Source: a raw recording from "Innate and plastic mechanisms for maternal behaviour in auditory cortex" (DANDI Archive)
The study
The authors image calcium in excitatory or inhibitory neurons of the auditory cortex of female mice while playing pure tones, pup distress calls, or calls morphed to be faster or slower. They ask how much of the cortex's sensitivity to pup calls is innate and how experience with pups and oxytocin shape it.

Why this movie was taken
It is one of many recordings, not chosen for what it shows. NV84 is a pup-naive virgin C57BL/6 female, never co-housed with pups; it is a control for hearing calls under the microscope on three consecutive days. This is day 2, with pure tones in half-octave steps. Sound times are not stored, so no brightening can be tied to a particular tone. One grey panel shows two-photon imaging in vivo of a calcium indicator (name not recorded) in excitatory neurons; a cell brightens as calcium rises with firing. Frames are 0.256 s apart; the 59 s clip is raw frames 114-347 of 1450. Each frame is a running mean of 3 (0.8 s), lightly smoothed, so fast events are blurred in time. Contrast is fixed; motion and bleaching are uncorrected. Scale is not recorded; the picture may be rotated or mirrored.

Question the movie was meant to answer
Do excitatory neurons in this cortex change in brightness while tones are played, and if so, which cells and when?

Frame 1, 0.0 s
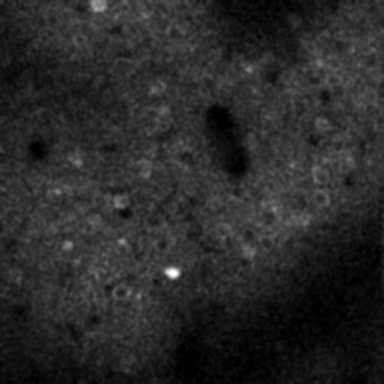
Excitatory neurons of the auditory cortex lie here in a living, pup-naive virgin mouse, mostly at low calcium. Several cell bodies appear as faint rings, such as the one near the very bright cell, because the indicator fills a thin shell of cytoplasm and is largely kept out of the nucleus. The hazy glow between them is neuropil, the unresolved dendrites and axons of many labelled cells. The elongated dark gap and the smaller round ones are probably blood vessels, which carry no indicator; the broad dim margins could be shadows of vessels above or weaker labelling.

When such a neuron spikes, voltage-gated channels admit calcium, which binds the indicator within a fraction of a second; brightness then outlasts the spikes while pumps and buffers clear it. In mouse auditory cortex generally, tones arrive through the thalamus, and neighbouring cells can prefer different frequencies, so each tone tends to recruit a sparse set. The recording asks which cells respond.

One compact cell far outshines the rest. It may be firing strongly, but it lacks a dark nucleus, so it could instead be an overfilled, unhealthy cell that stays bright; only a later fall would favour activity. A few other somata are modestly bright, which may reflect expression as much as firing.

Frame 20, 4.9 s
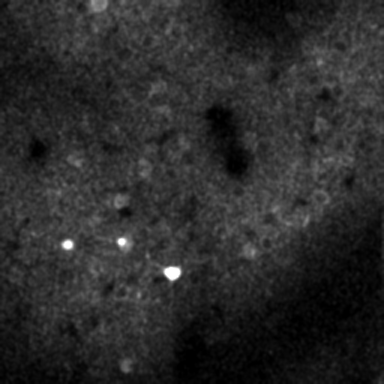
The brightest neuron fires in separate bouts: its calcium decays to a modest glow by 1.5 s, then surges from about 2.0 s and is clipped at the display limit from 2.3 to 4.9 s. This fall and recovery makes the overfilled, unhealthy cell I raised earlier unlikely. The clipped area shrinks near 4.4 s and grows again, so the plateau probably holds two overlapping spike bursts, the second arriving before pumps and buffers had cleared the first load. Thin processes show at its lower tip by 2.6 s and near an upper corner by 4.9 s, probably dendrites carrying calcium from back-propagating spikes.

Two neighbours join later. The middle one rises from 3.6 s and peaks near 4.4 s; the leftmost one brightens weakly near 0.5 and 2.0 s, then strongly by 4.6 s. Most somata stay dim, so activity is sparse and staggered rather than one shared burst. The middle cell has a compact bright core with a fainter rounded body beside it, possibly a dendrite and its soma partly out of focus, or two cells. A thin process beside its core already shows at 3.1 s, before the core fires, so it may belong to the brightest cell. Tones, ongoing cortical activity or local excitation could each drive this sequence.

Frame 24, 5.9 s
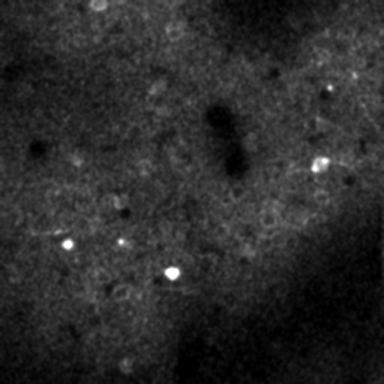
A previously faint neuron beyond the large vessel probably starts firing: its soma is barely detectable until 5.4 s, brightens at 5.6 s and more at 5.9 s, as running averaging would spread a quick calcium rise. Its centre stays dimmer than its two bright poles, fitting cytoplasmic indicator around a nucleus, with dendrites perhaps leaving from the poles, where faint processes now show. Two small spots farther off brighten with it, possibly dendrites cut in cross-section, from this cell or others.

A small focus shift could add to this, because ring-shaped somata and vessel outlines change form at the same time, and a thin process appears beside the leftmost active cell. The loss of the processes beside the brightest soma may likewise be refocusing rather than calcium clearance.

The middle neuron had already begun to dim by 5.4 s, so its calcium is probably being cleared, while the brightest and leftmost cells stay high. Activity remains sparse and staggered.

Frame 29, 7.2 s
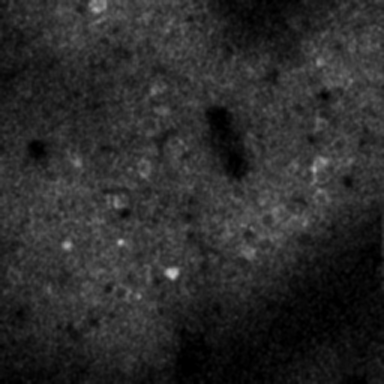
The active neurons have probably stopped or slowed firing and are clearing calcium. The cell beyond the large vessel peaks near 6.1 s, with thin processes extending from both sides, which supports dendrites, then falls steadily to a faint outline by 7.2 s: one brief bout, unlike the brightest cell's long plateau. The leftmost and brightest cells also decline over about a second, the brightest dropping below the display limit, so its plateau has ended. Such gradual decay fits pumps and exchangers removing calcium while the indicator releases it. The middle cell, already dimmed, changes little after 6.4 s.

The processes and the two distant small spots vanish by about 6.7 s, before the somata finish fading. Thin dendrites clear calcium faster for their volume, but a focus shift could also remove them: other ring-shaped somata appear, change or fade meanwhile. That shift may exaggerate the shared dimming, so a common end of a tone or network drive remains only a guess.

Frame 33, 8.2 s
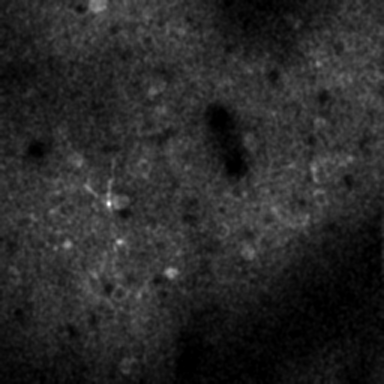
A different set of neurites now probably carries a calcium rise, while the previously active somata keep clearing theirs. Beside the rounded soma next to the small vessel, a compact spot is barely visible at 7.7 s. By 7.9 s it stands out with two thin processes running away from it, and both are brighter at 8.2 s. The adjacent soma hardly brightens, so the spot is more likely a branch point or a cross-cut trunk of another neuron whose cell body lies out of plane. Back-propagating spikes or a local dendritic spike could open calcium channels there.

Fainter processes also emerge near the ring-shaped soma below the middle cell, and that ring sharpens as other outlines change, so refocusing probably helps reveal them. Refocusing alone explains the intense spot less easily, since resting dendrites are usually dim.

The brightest soma falls further and the leftmost dims a little, consistent with continued clearance, whereas the middle cell stays bright without a clear new rise.

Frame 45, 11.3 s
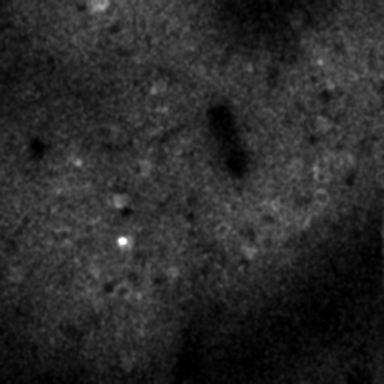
The middle neuron fires a second bout while the earlier active cells return toward rest. Its compact core jumps to the display limit by 8.7 s, and both the core and the rounded body beside it are brightest near 9.2 s. Both then decline to about 10.5 s and rise again slightly by 11.3 s, with the core clipped throughout. Their shared changes favour one neuron, with a soma partly out of focus and a thick dendrite or in-focus pole, though two coupled cells or stray light remain possible. A second, smaller burst of spikes near 11 s probably topped up the calcium before the first load had cleared.

The spot and processes beside the vessel-side soma fade by 9.2 s, just as this neuron peaks, so they probably reported another cell's brief event. A thin upright process, lying between the middle cell and the once-brightest soma, appears at 8.7-9.2 s and is gone by 9.7 s. It brightens as the middle cell fires and while the once-brightest cell is fading, so it more likely carries calcium from the middle cell or one active with it, although a focus shift could help reveal it.

The leftmost cell sinks into the neuropil, and the once-brightest cell becomes a faint rounded outline, further evidence against overfilling.

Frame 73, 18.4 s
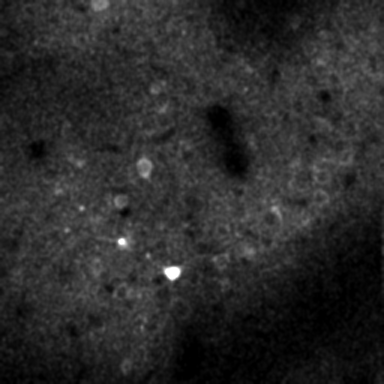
The network passes through a partial lull and then recruits several neurons again. The middle cell's second bout is cleared by 12.5 s, but it fires a short, weaker bout at 13.6-14.6 s. The leftmost cell brightens faintly with it, and a ring-shaped soma near the dim margin brightens near 13.3 s. An elongated body beyond the large vessel brightens at 12.5 s, either a small soma or a thick dendrite. These look like brief, separate events.

At 15.9-16.4 s the middle cell rises steeply together with the triangular neuron, the once-brightest cell. The upright process between them brightens too, as it did in the middle cell's last bout. Both somata then dim, but the triangular one loses most of its signal by 17.7 s while the middle core stays clipped. From 17.9 s the triangular cell surges again to the display limit, and a soma above the vessel-side cell brightens around a dimmer nucleus at the same moment, while the middle cell hardly changes. The neurons may share some input, but each has its own spiking history.

A thin process and a small spot near the triangular cell's upper corner probably belong to its dendrites, loaded by back-propagating spikes. A process beside the middle core brightens with the triangular surge, so it may be that cell's dendrite passing by. Other spots and a curved neurite appear too, though refocusing may help reveal these.

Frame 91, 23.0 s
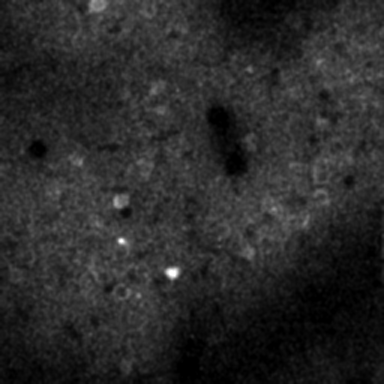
The burst of recruitment first peaks and then subsides cell by cell. The middle core brightens again at 18.7-19.2 s, a short new bout within the burst, then dims steadily to 22.3 s. A ring-shaped soma near the dim margin brightens over the same second and fades by about 21.5 s, probably a brief firing bout. The soma above the vessel-side cell stays bright until 19.2 s and is clearing its calcium by 20.0 s.

The triangular neuron holds its load longest. At 19.2 s a thin process extends from its lower tip, probably a dendrite carrying calcium from back-propagating spikes; it is gone by 20.0 s while the soma stays clipped. The clipped area is nearly constant to 21.0 s, falls quickly by 21.8 s, recovers a little at 22.5 s and shrinks again at 23.0 s. Spiking probably continued through the plateau, slowed near 21 s and briefly resumed, although clipping conceals the true peak.

The vessel-side soma brightens from 22.3 s and the middle core by 23.0 s, as their triangular neighbour dims, so new spiking is likely in both, with some help from refocusing possible. A faint ring now lies beside the bright core; this mismatch weakens my one-neuron reading and favours two cells, or a dendrite crossing a quiet soma.

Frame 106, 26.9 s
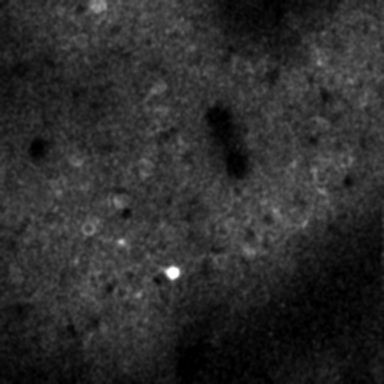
The triangular neuron finishes clearing one calcium load and then fires again. Its soma is below the display limit from about 23.3 s and settles at a modest glow from 24.6 to 26.1 s, so the earlier decline was probably real clearance, with some residual spiking holding it above rest. It climbs from 26.4 s and is clipped by 26.6 s, with a faint process on one side at 26.9 s. This fast rise after a slow fall fits a new burst of spikes opening calcium channels, with pumps then working more slowly.

The middle core does confirm a short bout: it peaks at 23.6-24.1 s, with a haze beside it, then dims to 25.6 s. It recovers slightly up to 26.6 s, as the triangular cell begins its surge, and is falling again by 26.9 s. This small rise could be a few spikes from shared input or light spilling from nearby activity; the large bouts remain separate. The vessel-side soma also fades.

A ring-shaped soma beyond the large vessel brightens abruptly at 23.6 s, peaks near 24.1 s and has mostly faded by 25.1 s. As it does, two small spots farther off brighten, at the sites of the pair seen at 5.9 s, although the cell beyond the vessel that accompanied them then is now quiet. Another ring, beside the middle cell, appears from 26.6 s. Both rings probably fired, their nuclei staying dark, although refocusing could contribute.

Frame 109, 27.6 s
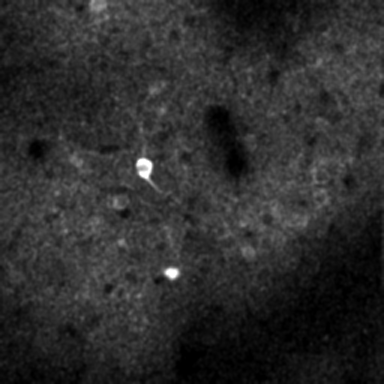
A new neuron fires hard, in the position of the soma above the vessel-side cell that was active near 18.4 s, so this is probably its second bout. Its outline is barely above the neuropil at 27.1 s, stands out as a bright shell at 27.4 s and reaches the display limit by 27.6 s. Averaging would spread an abrupt rise this way, so a rapid burst of spikes probably opened its calcium channels. The nucleus stays dimmer, as expected of cytoplasmic indicator in a healthy cell. A tapering process leaves one pole and a fainter one the opposite pole, brightening with the soma, which suggests dendrites loaded by back-propagating spikes. A third thin segment, between this cell and the triangular neuron, brightens at the same moment and is probably another branch of the new cell.

The triangular neuron peaks near 27.1 s and its clipped area has shrunk by almost half at 27.6 s, so it is already clearing calcium as the new cell fires; the middle core dims further. Recruitment therefore remains cell-specific, and focus alone could not produce such opposite changes. The ring beside the middle cell is brightest near 27.1 s and about half faded by 27.6 s, as a brief calcium event would be, although a slight focus change begins at the same time.

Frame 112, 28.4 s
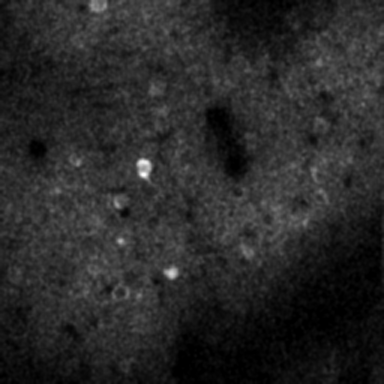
The two strongly active neurons have probably stopped or slowed their firing and are clearing calcium. The newly recruited cell is brightest at 27.9 s. Its bright shell then shrinks, and by 28.4 s most of it is below the display limit around a dimmer nucleus. This looks like a short, intense bout followed by removal through pumps and exchangers, and the fall argues against an unhealthy, calcium-overloaded cell. The triangular neuron drops below the limit by 28.2 s, but it has been falling since 27.1 s, so a shared end of input is unlikely.

The new cell's dendrites dim before its soma. Its upper process and the thin segment reaching toward the triangular neuron, which rose with it, are almost lost by 28.2 s, and the thicker lower process has lost most of its signal by 28.4 s. In cortical pyramidal neurons, dendritic calcium signals rise and decay faster than somatic ones (PMC6974354), which fits; but a ring-shaped soma below the middle cell sharpens from 27.9 s, so refocusing probably contributes. The middle core's slight brightening could likewise be focus rather than new spiking.

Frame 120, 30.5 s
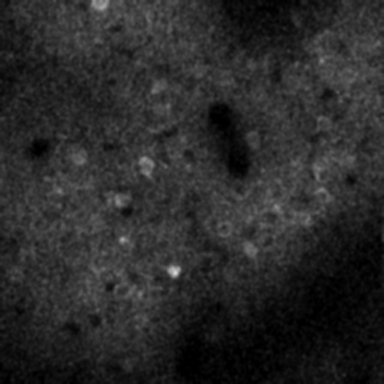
The recently recruited neuron finishes clearing its calcium, while the triangular neuron brightens again only modestly. The first cell's soma dims quickly to 29.2 s, then more slowly to a modest glow by 29.7 s. This slowing decay is expected as pumps and exchangers draw down a load with little new spiking to replenish it. A thin remnant of its lower process is still visible at 29.2 s, so although that branch dimmed early, a weak signal lasts about as long as the soma's.

The triangular neuron dims until 28.9 s, then brightens from 29.4 s to about 30.2 s, staying below the display limit, while the new cell stays low. A few spikes could explain this, but the tissue moves at the same time and by 30.5 s is in the largest shift so far: a ring beyond the large vessel appears, and a soma to the far side of the new cell changes from a crescent to a filled disc, as if sectioned at another depth. The rise is too small to separate from refocusing, and the middle core's slight recovery has the same doubt.

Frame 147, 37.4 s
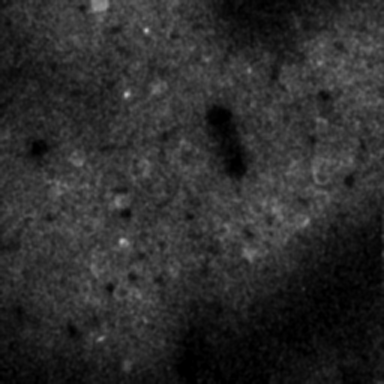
Activity passes from the triangular neuron to the middle cell, which fires two more bouts. The triangular soma has lost most of its signal by 31.7 s and melts into the neuropil afterwards, so its last rise, whether a few spikes or refocusing, left little calcium to clear. The middle core meanwhile jumps to the display limit by 31.7 s, eases at 32.8 s, surges larger by 33.8 s, then declines through 37.4 s. A second burst of spikes probably added calcium before the first load had cleared.

The rounded body beside the core glows with the larger surge, and at 37.4 s the core looks like the brighter pole of that body. This again favours one neuron, though stray light could produce the glow.

The soma above the vessel-side cell fades to near neuropil level, with only a slight rise near 33.0 s that is too small to call a bout. Small spots and short streaks brighten at scattered sites for a second or two each, and one spot near the field's edge does so at 33-35 s and again at 37.4 s. These are probably calcium rises in dendrites whose somata lie out of plane; vessel outlines shift by 37.4 s, so refocusing may reveal some.

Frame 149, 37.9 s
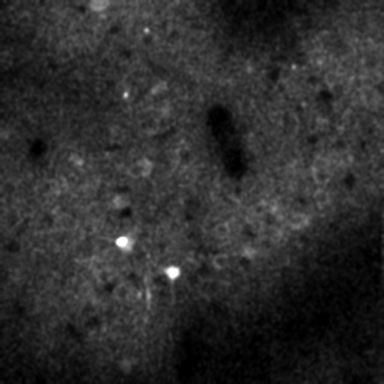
The middle and triangular neurons now fire almost together, as they did briefly near 16 s. The triangular soma, indistinguishable from neuropil at 37.4 s, is bright at 37.6 s and clipped by 37.9 s, while the middle core rises from a modest glow to a larger clipped area. Rapid spiking probably opened calcium channels in both. The matched onset, within the 0.8 s averaging, suggests shared drive from a tone or from ongoing cortical activity, but does not show the two are connected.

A thin process below the triangular cell brightens with its soma, which fits a dendrite loaded by back-propagating spikes. A fainter one beside the middle core may also be the triangular cell's, because it showed at 3.1 s and 27.1 s when that cell was active and the middle core was dim. The rounded body beside the core again brightens with it, favouring one neuron, though stray light remains possible.

The upright neurite between the cells brightens without a visible link to either soma. It also appeared in the middle cell's bouts near 9 and 16.5 s, the first while the triangular cell was falling, so it is probably a dendrite of the middle cell rather than of a third neuron. Nearby rings and vessel outlines change, so refocusing may help reveal it, but hardly explains the two large somatic rises.

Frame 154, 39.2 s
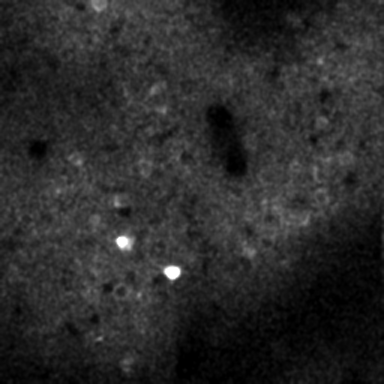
Both coactive neurons hold their calcium high, at or just past their peaks. The middle core and the glow beside it are largest at 38.1-38.4 s; the core then eases only slightly by 39.2 s, while the fainter body beside it loses more of its signal. The triangular soma's clipped area widens until about 38.7 s and is also slightly smaller by 39.2 s. Each cell has therefore probably fired for a second or more, and the slow turnover fits spiking that is beginning to slow. Clipping could hide the start of decay in either, so a difference in their timing cannot yet be read, and a shared trigger at onset remains possible.

The thin processes end sooner. The upright neurite peaks near 38.1 s and is nearly gone by 38.7 s, well before the middle soma to which it may belong. The process beside the middle core stays visible to 38.7 s, and the triangular cell's lower process thins away by about 38.9 s, while both somata stay clipped. In cortical pyramidal neurons dendritic calcium signals decay faster than somatic ones (PMC6974354), which would explain this, but a ring-shaped soma below the middle cell sharpens and the vessel-side soma changes outline meanwhile, so a focus shift probably contributes.

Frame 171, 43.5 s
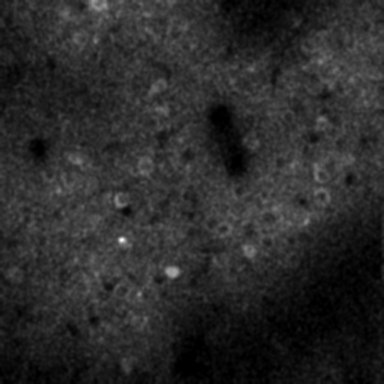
Both coactive neurons now clear their calcium over several seconds, the triangular cell first, and no new cell is strongly recruited. The triangular soma declines from 39.4 s and is almost below the display limit by 40.7 s, whereas the middle core holds near its peak until about 40.2 s. The middle cell therefore probably went on firing for about a second longer, or carried a larger hidden load. Its core then shrinks to a small spot by 42.0 s and is dimmest at 42.8 s. The rounded body beside it fades along with it, so one neuron remains plausible, but stray light would fade in the same way. The triangular soma recovers a little at 41.0-41.5 s, then declines to an even, moderate glow by 43.5 s. A few extra spikes may have interrupted its clearance, although a small focus change could produce so modest a recovery. The remaining glow suggests residual calcium or low-rate firing.

The middle core is slightly brighter again at 43.5 s, but the vessel-side soma sharpens into a crescent and rings beyond the large vessel become clearer then, so refocusing is at least as likely as new spiking. The same holds for the soma near the dim margin, which stands out from 42.8 s.

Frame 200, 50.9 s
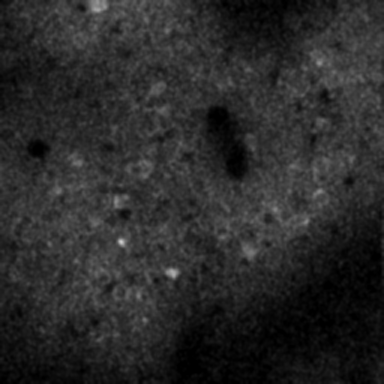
The triangular and middle neurons each fire again, at different times, and have cleared much of their calcium by 50.9 s. The triangular soma rises modestly at 44.8 s, dims to 47.1 s, then surges from 47.6 s and is clipped at 48.4 s with thin processes at its lower tip and one upper corner. These fit dendrites loaded by back-propagating spikes. They are lost by 49.7 s while the soma stays clipped, then it falls to a modest glow. The middle core brightens weakly near 47 s, dims while its neighbour surges, then fires from 48.9 s and peaks near 49.4 s, about a second after the triangular cell reached its plateau. Changes so offset in time are hard to explain by focus alone.

A distant soma beyond the round vessel stands out at 44.8 and 48.4 s, both times alongside the triangular cell, but it also rises weakly at 46.3 s as that cell dims. Shared input is possible, yet the match is weak evidence. A compact spot between the large vessel and the nearest dim margin brightens at 46.1 s and has mostly faded by 47.1 s. It flashed in the same place near 35 s, so it probably marks one small soma or cross-cut dendrite that is active from time to time.

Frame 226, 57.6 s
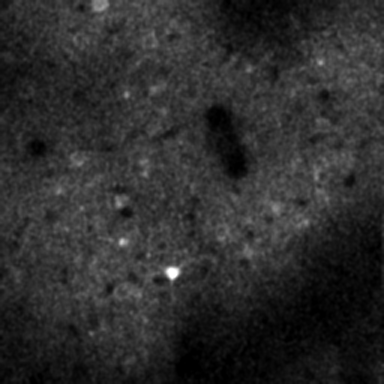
The middle and triangular neurons fire at different times, ending with a strong triangular bout. The middle core reaches the display limit by 52.0 s, falls to a modest glow by 53.3 s, surges larger by 55.3 s, then dims through 57.6 s. Two separate spike bursts, with calcium cleared between them, fit best. The rounded body beside the core glows with the larger surge, which is compatible with one neuron but also with stray light.

The triangular soma clears its old load by 53.3 s and stays near neuropil level until 56.6 s, even while its neighbour surges, so any shared drive is not obligatory. By 57.6 s it is clipped, with thin processes leaving its lower tip and both upper corners. Several dendrites filling at once fits back-propagating spikes in a pyramidal-type cell. The thin process beside the middle core reappears with this bout although that core is dimming, which again suggests it belongs to the triangular cell.

The compact spot between the large vessel and the nearest dim margin flashes again near 52.5 s. The same two distant spots that brightened with the cell beyond the large vessel at 5.9 s brighten together near 53.5 s and fade by about 54.3 s. That cell stays dim this time, so they are probably dendrites of another neuron.

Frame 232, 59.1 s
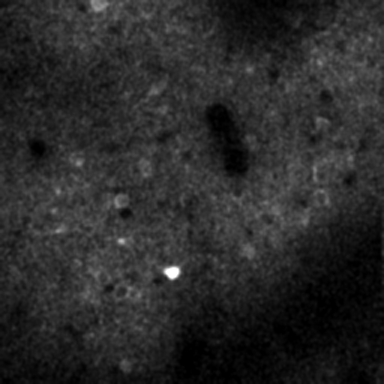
The triangular neuron holds its calcium high to the end of the clip, so it has probably kept spiking for more than a second. Its clipped soma shrinks slightly at 58.1 s, broadens to about 58.9 s and is a little smaller by 59.1 s. A second spike burst may have added to the first, though clipping hides the peaks. The process at its lower tip fades by about 58.4 s while faint stubs remain at the upper corners. Since the vessel-side soma and the rings below the middle cell sharpen around dark nuclei meanwhile, a focus shift could explain both this loss and part of the broadening.

A ring-shaped soma far from the active pair brightens at 57.9 s, is clearest at 58.1 s and is gone by 58.6 s, its nucleus staying dark: probably one brief firing event. The middle core dims to a small spot by 58.4 s, probably finishing clearance of its last load; its slight recovery by 59.1 s is too small to call new firing. A short streak brightens from 58.6 s beside the quiet leftmost cell, where one also showed at 5.9 and 34 s, perhaps a dendrite of an unseen neuron.

Across the clip, a few excitatory neurons fire repeatedly while most stay dim; without sound times, none of this can be assigned to tones.

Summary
Excitatory neurons admit calcium through voltage-gated channels when they spike. The indicator brightens, then fades over seconds as pumps and exchangers clear the load. Activity was sparse: most somata stayed near neuropil level while two neurons fired repeatedly. The triangular neuron, brightest at 0.0 s, probably fired bouts around 2-6 s, 16-17 s, 18-22 s, 26.5-28 s, 37.6-41 s, 47.6-50 s and 57-59.1 s, with weaker rises such as 44.8 s. It sank to a faint outline at 11.3 s, so it was not permanently overfilled. The middle neuron was active around 3.6-5.5 s, 8.7-11.5 s, 14 s, 16-20 s, 23-25 s, 31.7-36 s, 37.6-42 s, 49-50 s, 52 s and 55-56 s. About ten other cells joined briefly, including the leftmost cell (4.6-6.4 s), one beyond the large vessel (5.6-7 s) and one above the vessel-side cell (18-19 s, then strongly at 27.4-28.4 s). Thin processes brightened with several somata, probably dendrites loaded by back-propagating spikes. Focus shifts recurred, most strongly near 30-31 s, so faint, short-lived changes are less certain.

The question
The movie answers partly. It clearly shows that some excitatory neurons change brightness during the recording. The triangular neuron is bright at 0.0 s, nearly lost at 11.3 s and clipped at 27.6, 39.2 and 59.1 s. The middle neuron is clipped at 11.3 and 39.2 s but only modest at 27.6 and 59.1 s, and the cell above the vessel-side soma surges at 27.6 s as the triangular cell declines. Opposite changes in neighbours cannot easily be focus. Whether tones drove any bout is not answered: sound times are missing, and spontaneous activity would look the same. In another recording of this field on the same imaging day, made during pup calls, the triangular and middle neurons also fire in repeated bouts, so such bouts are not special to tones. Averaging blurs onsets, and clipping hides peak size and early decay.

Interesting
1. The triangular and middle neurons often fire alone, yet rise together near 16 s and at 37.6-37.9 s. Across the clip their brightness is not significantly related (correlation 0.18), so they do not truly alternate, and their rises coincide only slightly more often than expected from time-shifted traces. They could have different tone preferences with occasional shared drive, or fire largely independently. I am confident of the differing time courses but not of the cause. Aligning full traces to tone times, and comparing them with silent periods, would test this.

2. A rounded body beside the middle core glows with it (11.3 and 39.2 s), but a separate faint ring at 23.0 s conflicts with this. It could be one neuron with an off-plane soma, two cells or stray light. My confidence is low; a z-stack and motion-corrected, unmixed traces would decide.

3. Thin processes sort by the cell they follow. The upright neurite follows mainly the middle cell, while the process beside the middle core follows the triangular one, so nearness to a soma misleads about ownership. Processes often fade before somata, as near 38.7 and 49.7 s. Dendritic calcium signals do decay faster than somatic ones in cortical pyramidal neurons (PMC6974354), but focus shifts are a rival. Faster volumetric imaging, with a calcium-independent marker to correct for focus, would test both.

